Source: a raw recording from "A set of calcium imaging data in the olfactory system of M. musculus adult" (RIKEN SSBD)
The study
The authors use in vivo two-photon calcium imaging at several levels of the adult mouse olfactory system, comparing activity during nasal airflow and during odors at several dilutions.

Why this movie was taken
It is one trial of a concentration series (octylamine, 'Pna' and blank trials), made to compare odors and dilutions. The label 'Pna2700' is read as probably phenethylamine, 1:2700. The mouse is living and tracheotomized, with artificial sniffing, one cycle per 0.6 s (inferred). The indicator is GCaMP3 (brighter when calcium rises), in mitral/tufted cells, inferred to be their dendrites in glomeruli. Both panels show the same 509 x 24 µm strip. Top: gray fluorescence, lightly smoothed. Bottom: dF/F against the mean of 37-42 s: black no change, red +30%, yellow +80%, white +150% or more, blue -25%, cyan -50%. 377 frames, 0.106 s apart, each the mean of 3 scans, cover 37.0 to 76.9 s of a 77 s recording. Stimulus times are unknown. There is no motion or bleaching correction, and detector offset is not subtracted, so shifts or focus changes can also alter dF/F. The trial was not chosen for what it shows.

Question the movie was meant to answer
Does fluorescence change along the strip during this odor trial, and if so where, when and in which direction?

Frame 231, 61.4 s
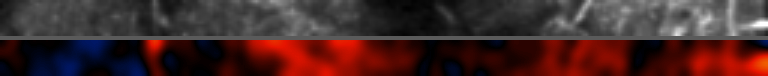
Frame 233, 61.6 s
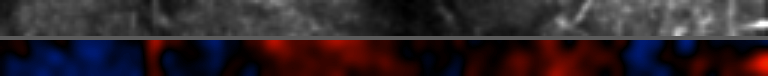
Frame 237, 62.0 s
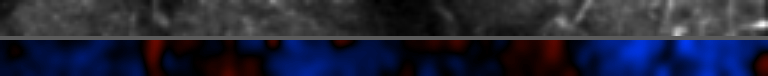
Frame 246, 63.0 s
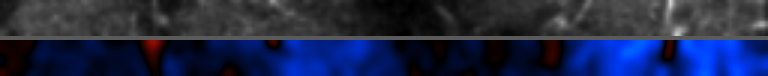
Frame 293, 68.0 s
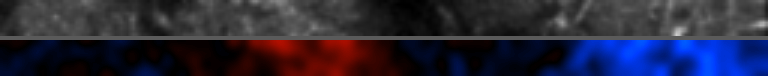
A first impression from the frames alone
Odor leaves the brightest glomerulus uncoupled from airflow for about eight seconds. Frames: the patch falls from reference at 61.6 s to 21-24% low at 63.0 s and stays there. Notes measure swings of about 1%, a fifth of those before odor, while the no-odor trial keeps swinging. Its level then hardly changes when the rhythm stops, as if airflow drive had already ended for this glomerulus. Established knowledge: airflow responses of sensory neurons use the same cAMP signaling cascade as odor responses, and some amine receptors for phenethylamine are very sensitive. Inference: strong odor activation may desensitize those axons and so erase their airflow signal, although presynaptic inhibition or lasting inhibition of the mitral/tufted cells fits too. The receptor identity is a guess.

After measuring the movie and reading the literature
Odor silences one glomerulus's response to airflow
In one mouse, in 3 of 3 trials of one odor, the glomerulus most strongly excited by it nearly stopped following the ongoing rhythmic nasal airflow once the odor ended and only partly resumed before the airflow was stopped some 8 seconds later; the cause was not tested.

Untested first: these movies hold no sensory-axon or glutamate signal, no drug and no recovery to completion, so the cause cannot be decided here. All counts are of one glomerulus in one mouse.

In this strip several glomeruli rise and fall with each 0.6 s cycle of artificial sniffing without odor; the bright and middle ones drop to a flat, lower level when the rhythm stops near 70.3 s. The first reader claimed that after odor the brightest glomerulus loses this rhythm while airflow continues. It does, in 3 of 3 Pna trials: swings fall to 0.10-0.11 of their pre-odor size at 62.5-65.5 s and return only to 0.22-0.40 by 70 s, against 1.04 and 0.92 in the blank. The mean level meanwhile sits at the no-airflow level: -16 to 23% of the airflow-driven part remains, against 83-110% in the blank. In the same frames the middle glomerulus keeps its rhythm and by 65.5-70 s exceeds it (1.35-1.51), so air was moving and the measurement could see it. Phase jitter, cancellation inside the patch, motion, saturation and the averaging of scans do not produce the effect. Two corrections: the swings are near zero for about 3 s, not eight, and the end is set by the airflow stopping.

The signal comes from mitral/tufted dendrites (cell type inferred). It shows that the output side responds little to airflow, not that sensory axons have stopped. The reader's preferred idea, desensitized axons, is possible, but the data count against excitation as the general reason. The middle glomerulus is excited in 4 of 4 odor trials and is enhanced afterwards. And swings can be lost without excitation: with octylamine the bright patch falls from 9.8 to 2.3% during odor, and the left glomerulus from 10.3 to 3.3% during and 1.7% after it, with no rise in level. This also means that post-odor loss is not unique to the brightest glomerulus. I put lasting suppression in the bulb at about 65%, desensitization at 18%, lingering inhibitory odor at 10%. GCaMP3 nonlinearity may deepen the apparent loss.

The nearest paper opened, PMC8059884, reports suppressed tuft calcium with reduced glutamate during odor, which fits reduced input; PMC8578712 finds suppression persisting under GABA-B block. What is left as new is the loss of airflow rhythm for seconds after odor in one glomerulus beside an enhanced one. The source paper and the closest lead, on odor afterimages, could not be read, so this is best called a new case of a known kind.

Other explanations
1. Desensitization of the sensory neurons through a cascade shared by odor and airflow (about 18%). For: most strongly excited glomerulus; level reaches the no-airflow level; slow return; PMC8059884 lists sensory adaptation as a possible cause. Against: the middle glomerulus, also excited by odor in 4 of 4 odor trials, is enhanced late, not lost; the left glomerulus loses its swings after octylamine with no mean rise. Excitation is therefore neither sufficient nor, for swing loss in general, necessary. Not excluded for the bright patch.
2. Lingering odor (about 10%). An excitatory residue is excluded by the low level; an inhibitory or antagonist residue is possible. Against: no deeper loss at the higher labelled concentration, but this is a weak test since the odor response is itself flat (level 1.68, 1.60, 1.64) and the labels are inferred.
3. Indicator floor: GCaMP3 may hide small swings at low calcium. It would turn 'no response' into 'response below detection' and cannot explain why calcium is low. In octylamine swings vanish at a level of 0.89, above the floor, so it is not the only cause there.
4. Valve or airflow change (under 3%): blank normal after 62 s. The valve does affect this glomerulus during the odor period even in the blank, so in-odor comparisons are not clean.
5. Motion, focus, bleaching or processing (under 2%).

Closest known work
Nearest opened: PMC8059884 (passages). Same: suppressed calcium in mitral/tufted tufts of single glomeruli, usually with reduced glutamate; adaptation offered as a cause. Differs: suppression scored from odor onset to 0.5 s after offset. Left as new against it: a loss of airflow rhythm lasting seconds after odor in one glomerulus while another is enhanced.
PMC8578712 (passages): suppression survives GABA-B block; differs, during odor.
PMC5719977 (passages): mitral cells adapt to sustained odor; differs, no airflow-only coupling afterwards.
PMC7378796 (passages): sniff-locking in sensory, mitral and tufted cells; differs, no post-odor loss in passages read.
PMC3027679 (passages): nasal airflow shapes mitral/tufted rhythm; differs likewise.
PMC13116878 (passages): airflow-driven basal glomerular map; differs, minutes, not cycles.
PMC3578271 (passages): off responses and inhibition in juxtaglomerular neurons; differs, other cells.
Not available: PMC3761593 (Patterson 2013, odor afterimage), the nearest lead by title, and PMC4299258 (Connelly 2015, receptors underlie mechanosensitivity). Either could reduce the novelty. That mitral/tufted cells can be inhibited after odor is established knowledge, from memory.

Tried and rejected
Phase jitter instead of amplitude loss: rejected by band power. Cancellation within the patch or one dominant structure: rejected, 32-36 of 36 tiles in 3 of 3 trials. Insensitive measurement: rejected, neighbor's 19-30% swings seen in the same frames. Processing: averaging 3 scans over 0.106 s at 1.67 Hz would shrink swings about 5% (calculation), equally before and after; gamma was inverted; the dF/F panel was not used; blur cannot remove swings over a patch 110 px wide; the excerpt does cut off recovery, because airflow stops. One strip and plane: the rest of the glomerulus is unseen. Light from the middle glomerulus as source of the late residue: not excluded, its phase is close (0.36 v 0.28), though the region between swings far less in absolute terms.

Measurements against my reading: swings not zero early; partial return to 22-40%; 13 of 36 tiles above half by 65.5-70 s in 1:900; 9-23% of the airflow-driven level left at first in 1:2700 and 1:900; enhancement of the middle glomerulus is not special to Pna (also octylamine, 1.47) and appears only after about 65 s; pre-odor swings were smaller in Pna trials (9-14%) than in the blank (16%), so carry-over between trials is possible.

